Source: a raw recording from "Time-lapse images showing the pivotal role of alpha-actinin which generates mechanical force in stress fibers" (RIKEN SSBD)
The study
The authors examine the actin crosslinker alpha-actinin in stress fibers of mouse C2C12 myoblasts, comparing cells expressing an shRNA against all four isoforms with cells expressing a non-targeting shRNA. The collection holds confocal time-lapses, FRAP of GFP-actin and phase-contrast migration movies.

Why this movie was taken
It is one of several confocal recordings of knockdown and control cells, not chosen for any event. "actKO" means knockdown here, not knockout. A live knockdown cell sits on a fibronectin-coated dish, 3-8 h after seeding, at 37 C and 5% CO2. Green is myosin IIA-GFP; magenta is LifeAct-mCherry (filamentous actin, including stress fibers); overlap looks white. There is one panel: a single confocal plane, so anything out of focus is missed. It has 21 frames, 30 s apart, from 0 to 10 min; 0.160 µm per pixel, field 154 µm wide. No stimulus or drug is recorded. Each channel has its own fixed contrast, so colour balance does not give relative protein amounts. Drift and bleaching are uncorrected; gradual overall dimming or colour shift is probably photobleaching (inferred).

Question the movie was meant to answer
How do myosin IIA and filamentous actin in stress fibers behave over 10 min in a cell with alpha-actinin knocked down?

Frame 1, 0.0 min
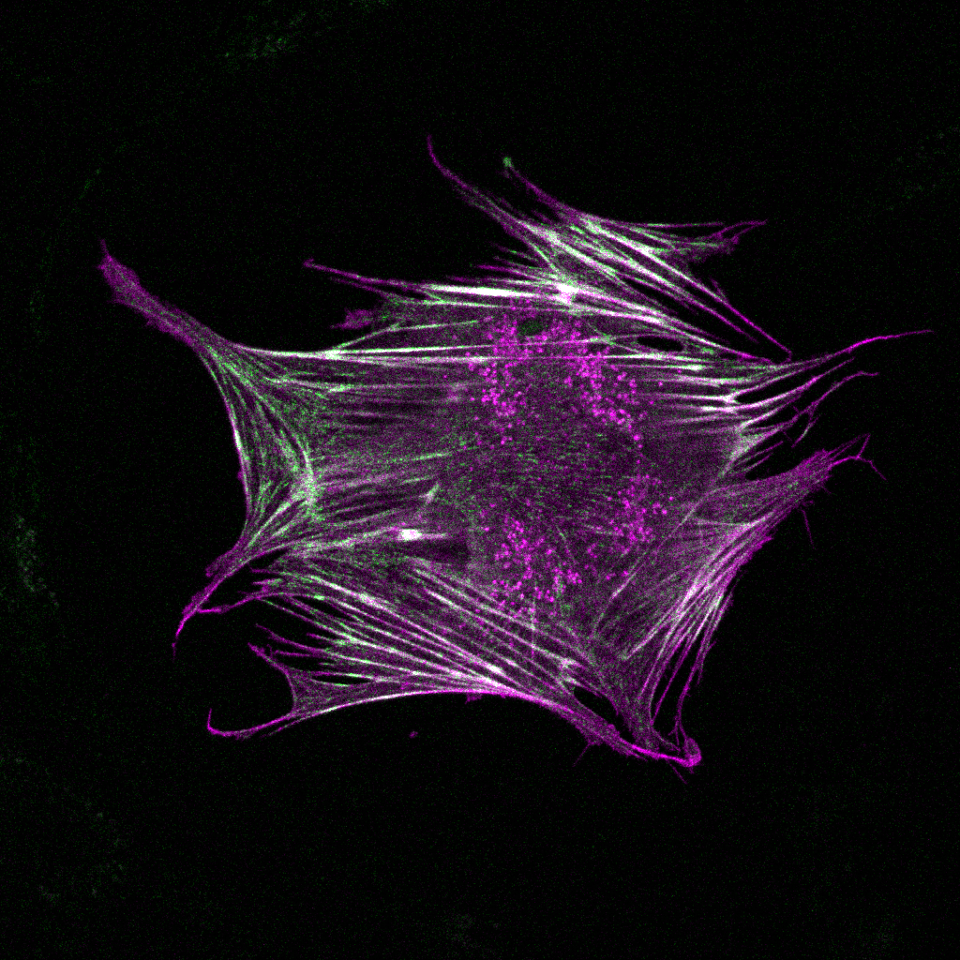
This C2C12 myoblast pulls on its fibronectin substrate through stress fibers, bundles of actin filaments that bipolar myosin IIA filaments slide past one another. In normal cells, alpha-actinin crosslinks these bundles, often in bands alternating with myosin, and crosslinkers are thought to limit myosin-driven flow of filaments within a bundle so that force reaches the integrin adhesions [PMC11347286]. With all four isoforms knocked down, the movie asks whether actomyosin bundles stay intact and where their myosin goes; the remaining alpha-actinin is not visible here.

The cell still has many stress fibers. LifeAct and myosin IIA coincide along thick, nearly parallel bundles near the margins, while most pointed tips and thin processes carry actin with little myosin, as expected of adhesive ends or retraction fibers; one upper process is an exception and ends in a small myosin IIA-rich bead. The edges bow inward between these tips, which suggests that the cell is under contractile tension. Bundles converge on a few dense actomyosin foci, and one short, very bright clump lies on the left side of the cell body, tapering into a thin actin-rich tail that points toward the cell center. These could be places where filaments have been gathered by contraction, but one frame cannot show that. The central cell body has few thick bundles and instead holds short myosin IIA streaks in a finer meshwork. The round LifeAct-mCherry puncta clustered around the center contain little myosin and are probably vesicles, perhaps lysosomes, where mCherry resists acid and protease [PMC3931630], rather than stress-fiber actin.

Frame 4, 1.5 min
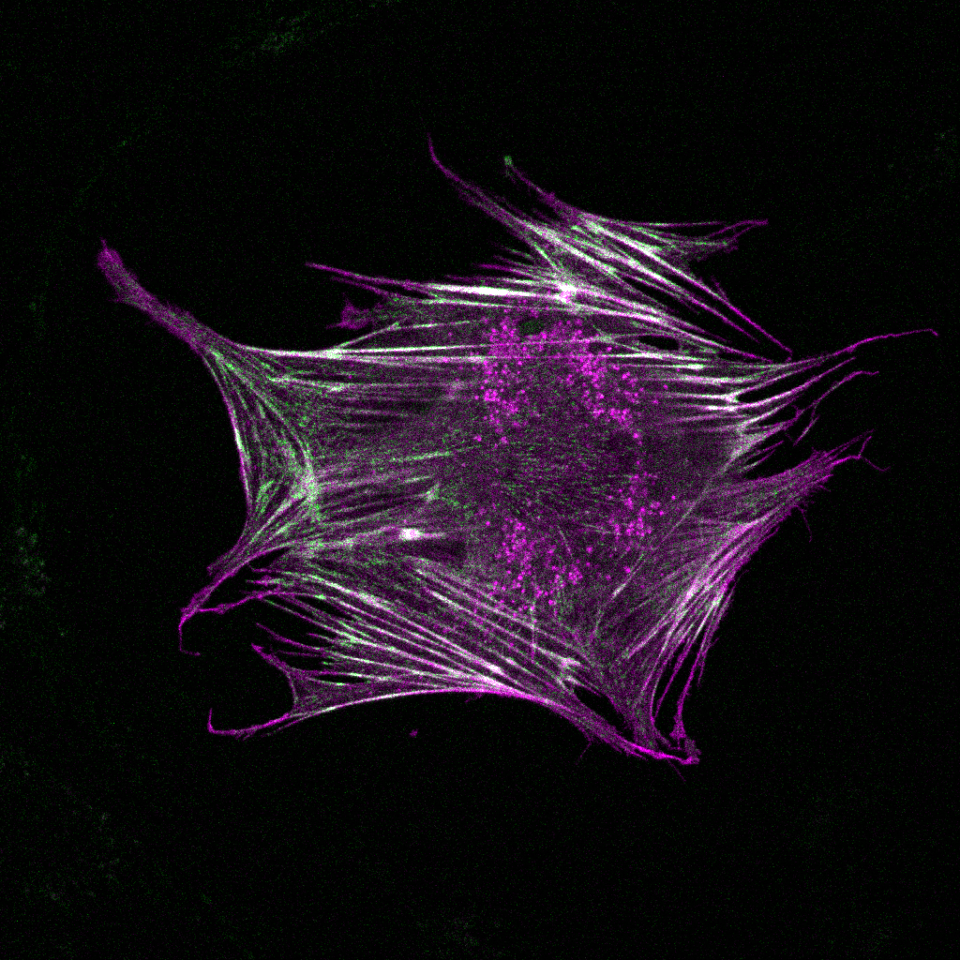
The cell's contractile framework holds steady for these 90 seconds, while its thin margins and vesicles keep moving. The thick marginal bundles keep their positions, myosin IIA stays along them, and the inward-bowed edges between adhesive tips barely shift. No bundle visibly snaps or collapses, so tension and anchorage are probably close to balanced even with alpha-actinin depleted; remaining alpha-actinin or other crosslinkers could contribute. The bright actomyosin clump on the left also stays put, so it is not being drawn quickly toward a neighbouring bundle.

Actin remodels mainly at the periphery, in both directions. The process farthest to the right pushes out by nearly 2 µm in the first minute and then starts to draw back. A small LifeAct-rich flap on the upper left margin brightens, the upper-left process moves its broad end toward the tip and thins behind it, and the rounded actin-rich tip at the lower right loses about a third of its area. These are probably local actin assembly and membrane retraction rather than whole-cell contraction. The LifeAct puncta shuffle individually between fibers that stay still, supporting the idea that they are mobile vesicles.

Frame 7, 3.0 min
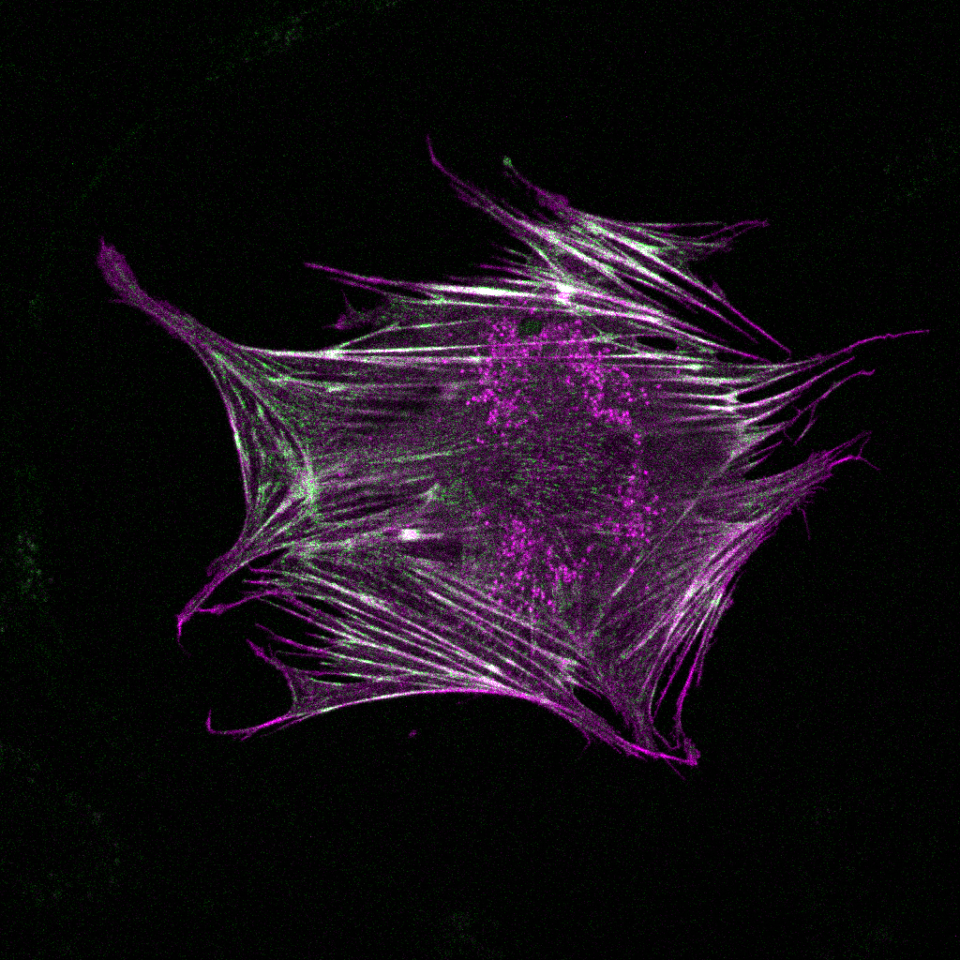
The contractile framework again holds its shape, so by 3 min the depleted cell has kept its main bundles anchored, and apparently under tension, without visible rupture. Myosin IIA stays along the marginal fibers, and the bright actomyosin clump remains beside the same bundle, neither spreading nor travelling. That makes it more likely a long-lived aggregate or bundle end than a rapid contraction in progress, though position alone cannot show whether its molecules exchange.

The cell edge both retracts and protrudes locally. The small flap on the upper left margin collapses by 2.5 min to a few LifeAct-rich remnants and a fine spike, then brightens only slightly. The thin process farthest to the right shortens by roughly 1-1.5 µm, and the fine thread trailing from the lower-left tip draws in, probably as small attachments release. Meanwhile, a LifeAct-rich, myosin-poor patch widens along an upper process, which fits a small protrusion driven by actin assembly, and the narrow process above the lower-left margin begins to lengthen, by nearly 1 µm. The major adhesive corners hold, so these changes have little visible effect on the cell's overall shape. LifeAct puncta keep rearranging around the center, while the short myosin IIA streaks there persist.

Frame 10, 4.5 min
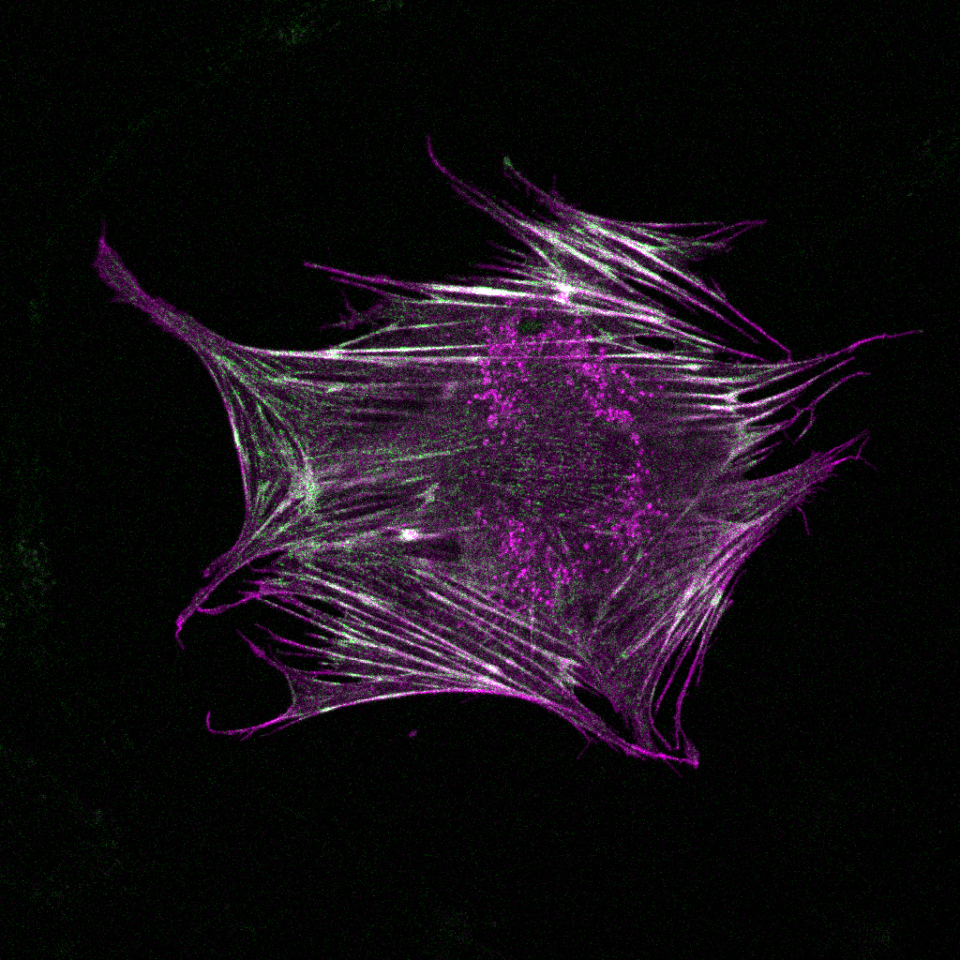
The cell keeps its main bundles in place while its small protrusions turn over within a minute or two. Along the upper process, the LifeAct-rich patch that had widened by 3 min collapses to a narrow strand with a short spike, so that protrusion was transient and probably failed to form lasting adhesions. What was left of the flap at the upper left margin thins further into spiky remnants, lowest at 4 min. The process farthest to the right loses roughly another 1 µm, while the narrow process above the lower-left margin grows by about 2 µm and the upper-left process lengthens its fine, myosin-poor spike by about 1 µm, so the edge is not simply retracting.

Myosin IIA remains along the marginal bundles. The bright clump stays put but begins to compact: its myosin-rich head shortens from about 4 to 3 µm and its actin tail draws in, which fits a bundle end contracting slowly on itself. Because the edges keep their inward bow, the peripheral losses probably involve weakly attached membrane and actin rather than the main anchors. A thin oblique fiber on the right of the cell body looks dimmer, but by no more than the cell-wide bleaching. LifeAct puncta keep shuffling around a central zone of persistent short myosin streaks, possibly next to the nucleus.

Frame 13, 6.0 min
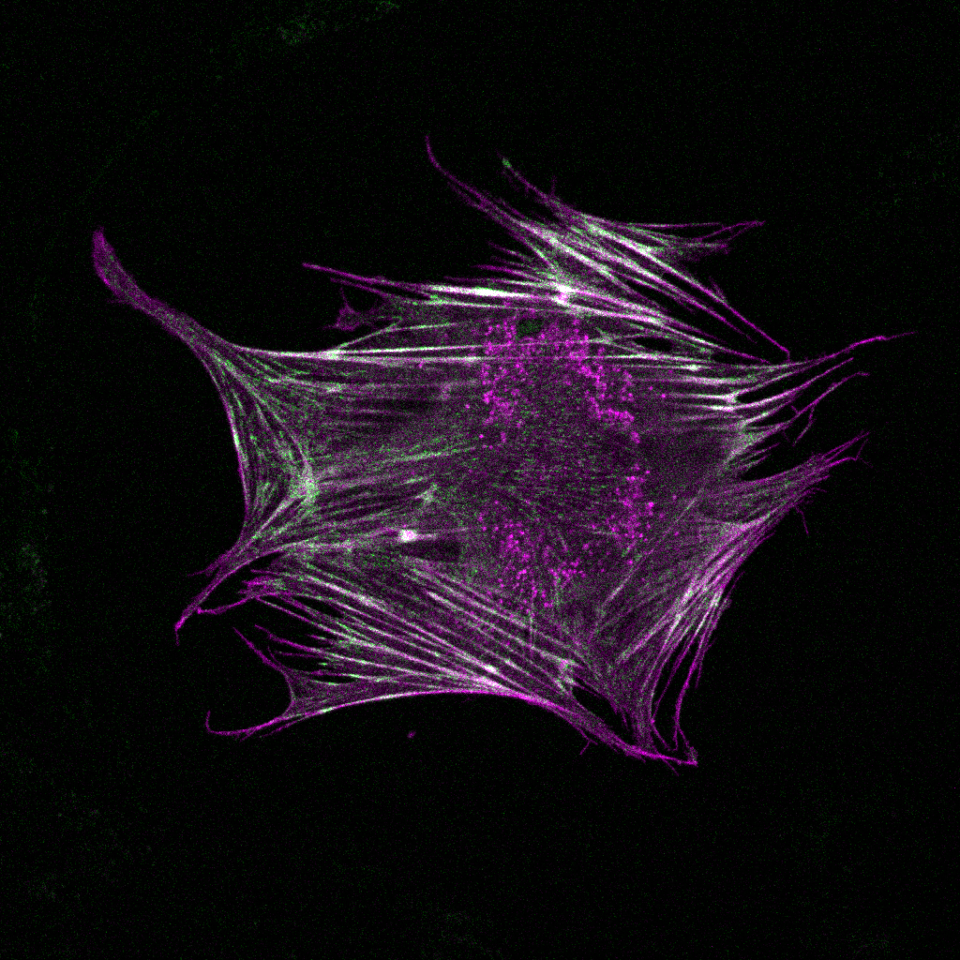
The cell rebuilds protrusions at sites that had just retracted, while its main bundles remain in place. The small flap on the upper left margin, reduced to spiky remnants at 4.5 min, fills out again into a LifeAct-rich, myosin-poor web. This looks like renewed actin assembly at a site that cycles between protrusion and withdrawal. The fine spike on the upper-left process is gone, leaving a broader, rounded tip that doubles in width while pulling back by only about half a micrometre, so the spreading tip has probably absorbed the spike. The farthest right process shortens by another 1 µm, keeping the steady pace of roughly two-thirds of a micrometre per minute it has held since 1 min, as expected of a process being reeled in rather than snapping back. The rounded tip at the lower right also keeps shrinking.

Myosin IIA still lines the marginal bundles, whose inward bow is unchanged, and the bright actomyosin clump stays put as a shorter, rounder body. At 6 min, depletion has still produced no visible bundle rupture, though slow sliding or molecular exchange would not necessarily show. Among the fixed fibers, LifeAct puncta keep regrouping locally around the center, with no clear net movement.

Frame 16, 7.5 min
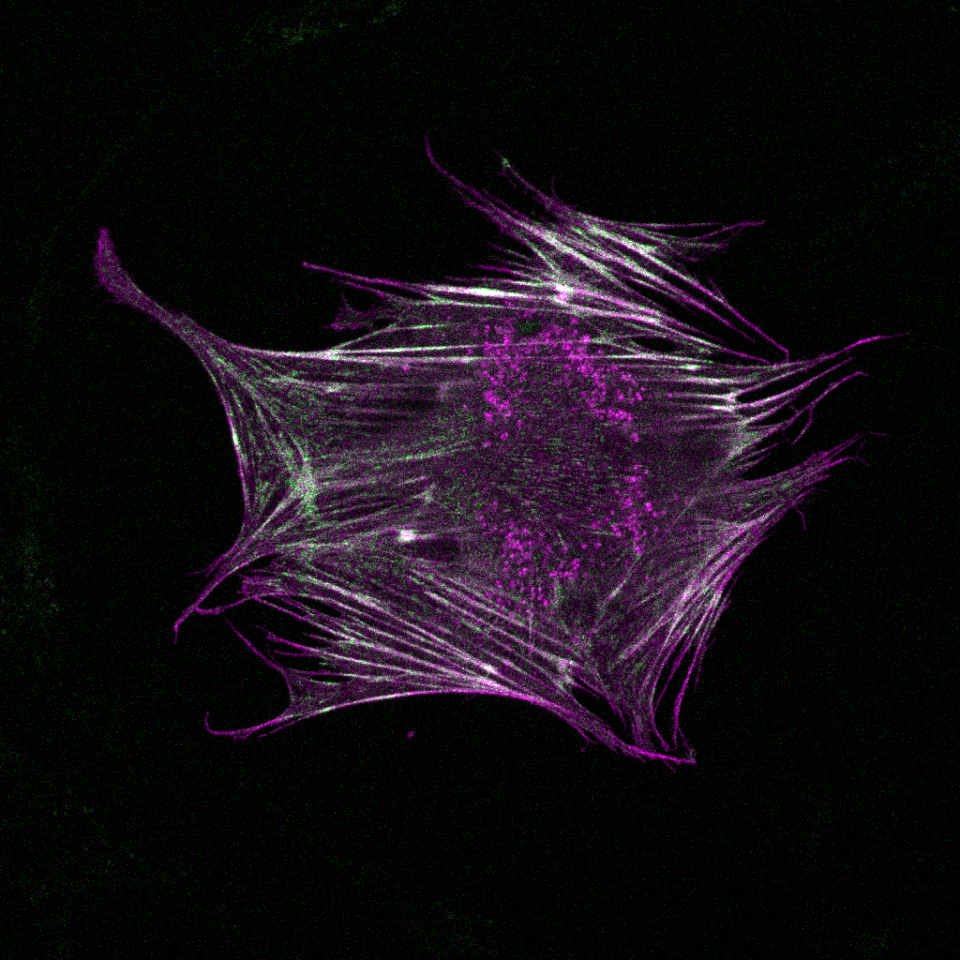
The cell extends fine membrane processes while others draw in, and its main bundles stay anchored. A thin, myosin-poor spike grows by roughly 3 µm from the adhesive corner on the right, starting after 6 min, and the narrow process above the lower-left margin lengthens by a little under 2 µm; local actin polymerization is the likely driver, and the lack of myosin IIA suggests these tips bear little contractile load. The farthest right process loses about another 1 µm at an unchanged pace. The upper-left process thins slightly behind its still broad tip, while the rebuilt flap near it persists as an angular web.

Near the lower right of the cell body, the meshwork beside an oblique fiber becomes darker, leaving the fiber more distinct. This could be local actin loss or cortex leaving the focal plane; the fiber itself keeps its LifeAct and myosin IIA. The bright clump and central myosin streaks persist.

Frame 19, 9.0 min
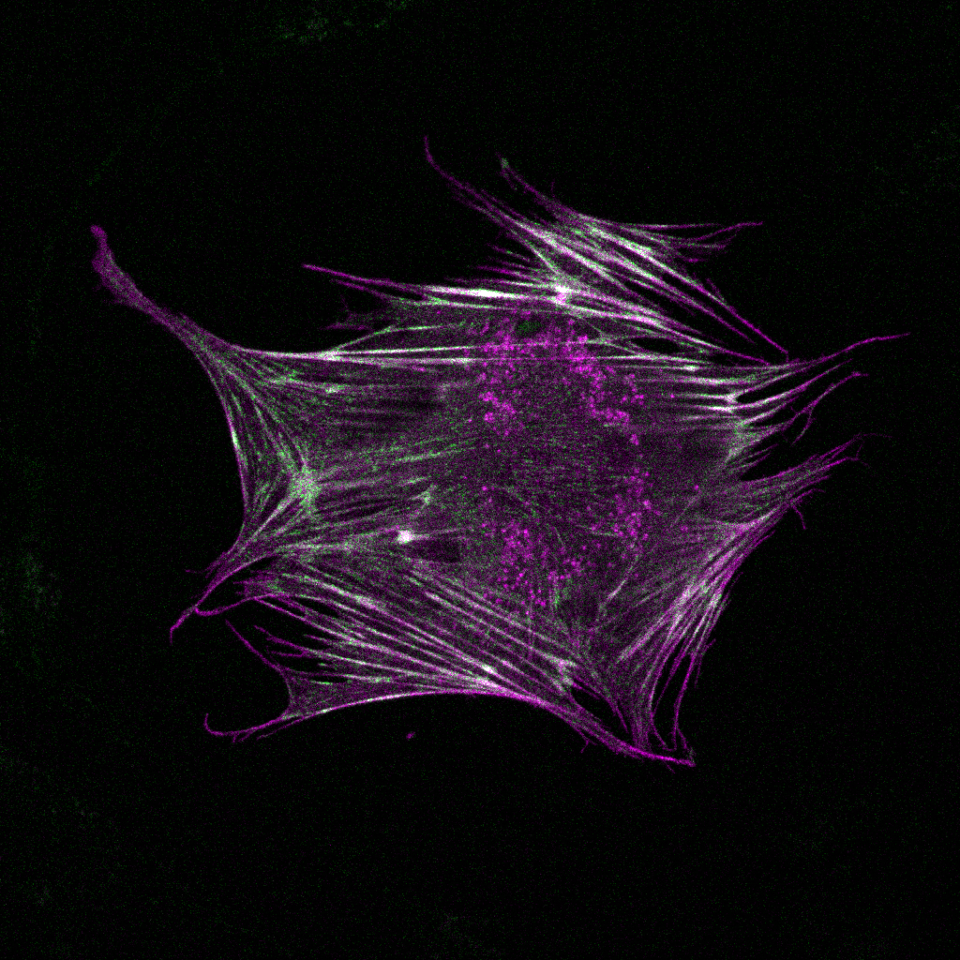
The cell withdraws the same small flap a second time, while its main bundles stay anchored. The web rebuilt on the upper left margin by 6 min thins back to faint, spiky remnants, losing about half of its LifeAct-rich area within about a minute. This supports repeated protrusion and retraction at one site, probably because new actin assembly there fails to gain firm adhesion. The upper-left process also narrows at its tip, which becomes a thin knob, while the spike at the right corner keeps its length, so edge behaviour remains local. Two longer trends end here: the farthest right process stops shortening, after drawing in by about 5 µm from its greatest length, and the narrow process above the lower-left margin stops growing. The right process may have reached a firmer attachment, though none is labelled.

Myosin IIA still lines the marginal bundles, and the actomyosin focus behind the left edge and the bright clump hold their places, although the clump's actin tail continues to shorten. The oblique fiber near the lower right also persists. LifeAct puncta keep regrouping around the center without clear net movement.

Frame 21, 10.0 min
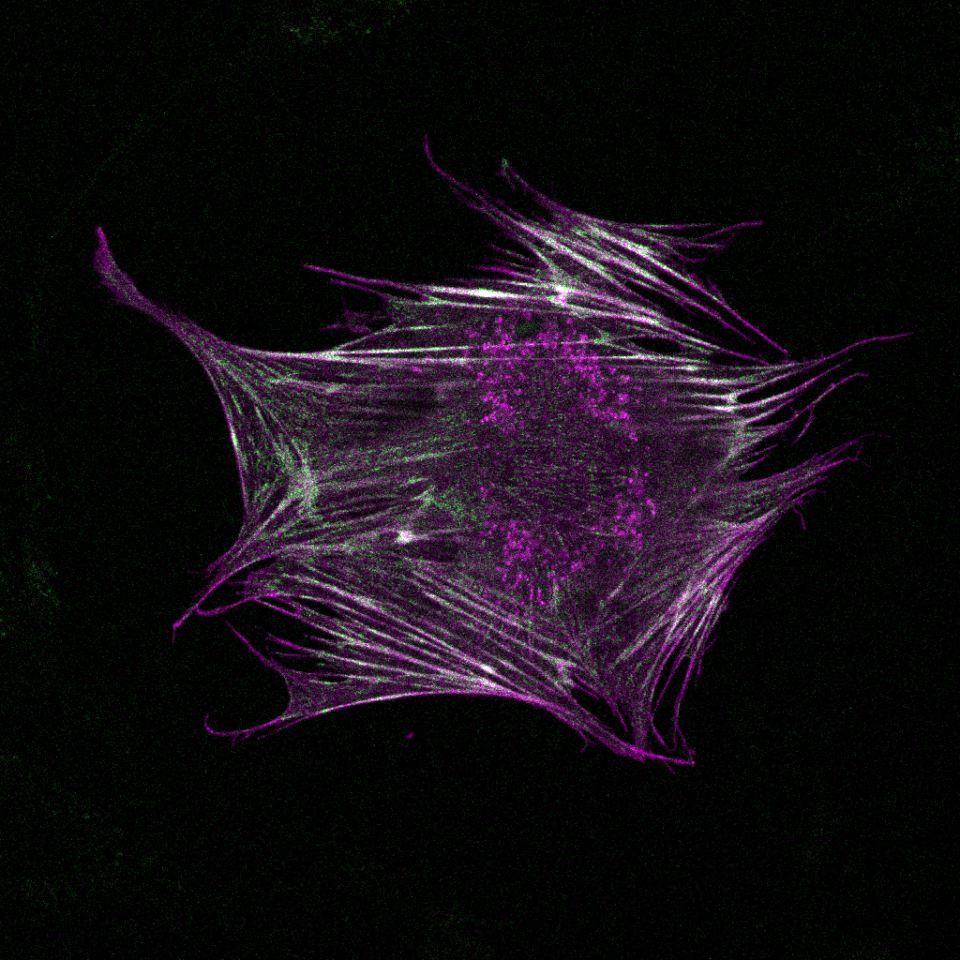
The cell ends the recording with its stress-fiber framework intact, while its edge keeps cycling. The small flap on the upper left margin begins to refill with LifeAct-rich, myosin-poor web, which fits another round of actin assembly at a site that has already withdrawn twice. The upper-left process trades its rounded tip for a point, and the farthest right process, which had stopped shortening, regrows by about half a micrometre.

The oblique fiber near the lower right becomes less continuous. Its lower end fades by more than bleaching explains, through disassembly or by leaving the focal plane, but its upper part remains visible with both LifeAct and myosin IIA. The actomyosin focus behind the left edge stays put and keeps most of its signal, and the bright clump persists as a compact body.

Over 10 min, this depleted cell keeps myosin IIA on its main bundles without visible rupture or collapse, so residual alpha-actinin or other crosslinkers probably suffice. Without a control cell, the movie cannot show whether tension or molecular exchange is altered.

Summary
This C2C12 myoblast appears to hold itself taut with stress fibers, in which myosin IIA pulls on actin bundles anchored to fibronectin. Inward-bowed edges between pointed, mostly myosin-poor tips suggest that this pull is balanced by adhesion. From 0 to 10 min the thick marginal bundles keep their places and their myosin IIA, with no visible rupture or collapse.

Change is concentrated in thin structures. The flap on the upper left margin collapses by 2.5 min, is thinnest at 4 min, refills to a broad web by 6-7.5 min, loses about half its area by 8.5 min and is refilling at 10 min, probably through repeated actin assembly without lasting adhesion. The farthest right process first extends by nearly 2 µm, then shortens steadily by about 5 µm between 1 and 7.5 min and stops, regrowing slightly at the end. The process above the lower-left margin grows by about 5 µm between 1.5 and 7.5 min and then holds. The upper-left process spreads its tip and later narrows it. LifeAct puncta, probably vesicles, regroup around the center without clear net movement.

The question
The movie answers this partly. Myosin IIA and actin remain together on the main bundles, which neither break nor shift much beyond drift; along the left edge the myosin pattern moves by less than about 1 µm in 10 min. Both signals fall by roughly a quarter to a third, as expected of bleaching. The thin oblique fiber at the lower right fades largely with this bleaching and is still visible at 10 min; only its lower end is lost faster, and that may have left the focal plane. Stable outlines do not show whether filaments exchange or slide over short distances. Two non-targeting control cells from the same collection also kept their main bundles for 10 min, so this stability does not by itself distinguish knockdown from control. With so few cells and no measure of remaining alpha-actinin, none of this can be attributed to the knockdown.

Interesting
1. The bright actomyosin clump begins as a bright head with a thin actin tail. The head shortens from about 4 to 3 µm, mostly between 3 and 5 min, and the tail draws in by about 2 µm by 10 min. Its signal falls no faster than bleaching, which favours a contracting or detached bundle end over disassembly, although the clump is partly saturated. I am fairly sure of the shape change, not the cause. Z-stacks, FRAP and brief myosin inhibition would help.

2. The upper-left flap regrows where it withdrew. A local protrusion signal may persist while adhesions fail to mature. The cycling is clear, with low points about 4.5 min apart, but barely two rounds do not establish a period. Faster imaging with a paxillin marker, in control and knockdown cells, would test this.

3. Short myosin IIA streaks stay in the central zone, in roughly parallel rows with little thick actin. Their pattern is still recognisable after 10 min but changes more than that of the marginal bundles. They may be myosin filament stacks in cortex below or above the nucleus. I am moderately sure they are real and unsure of their location. Super-resolution z-stacks with a nuclear stain would show their height and order.

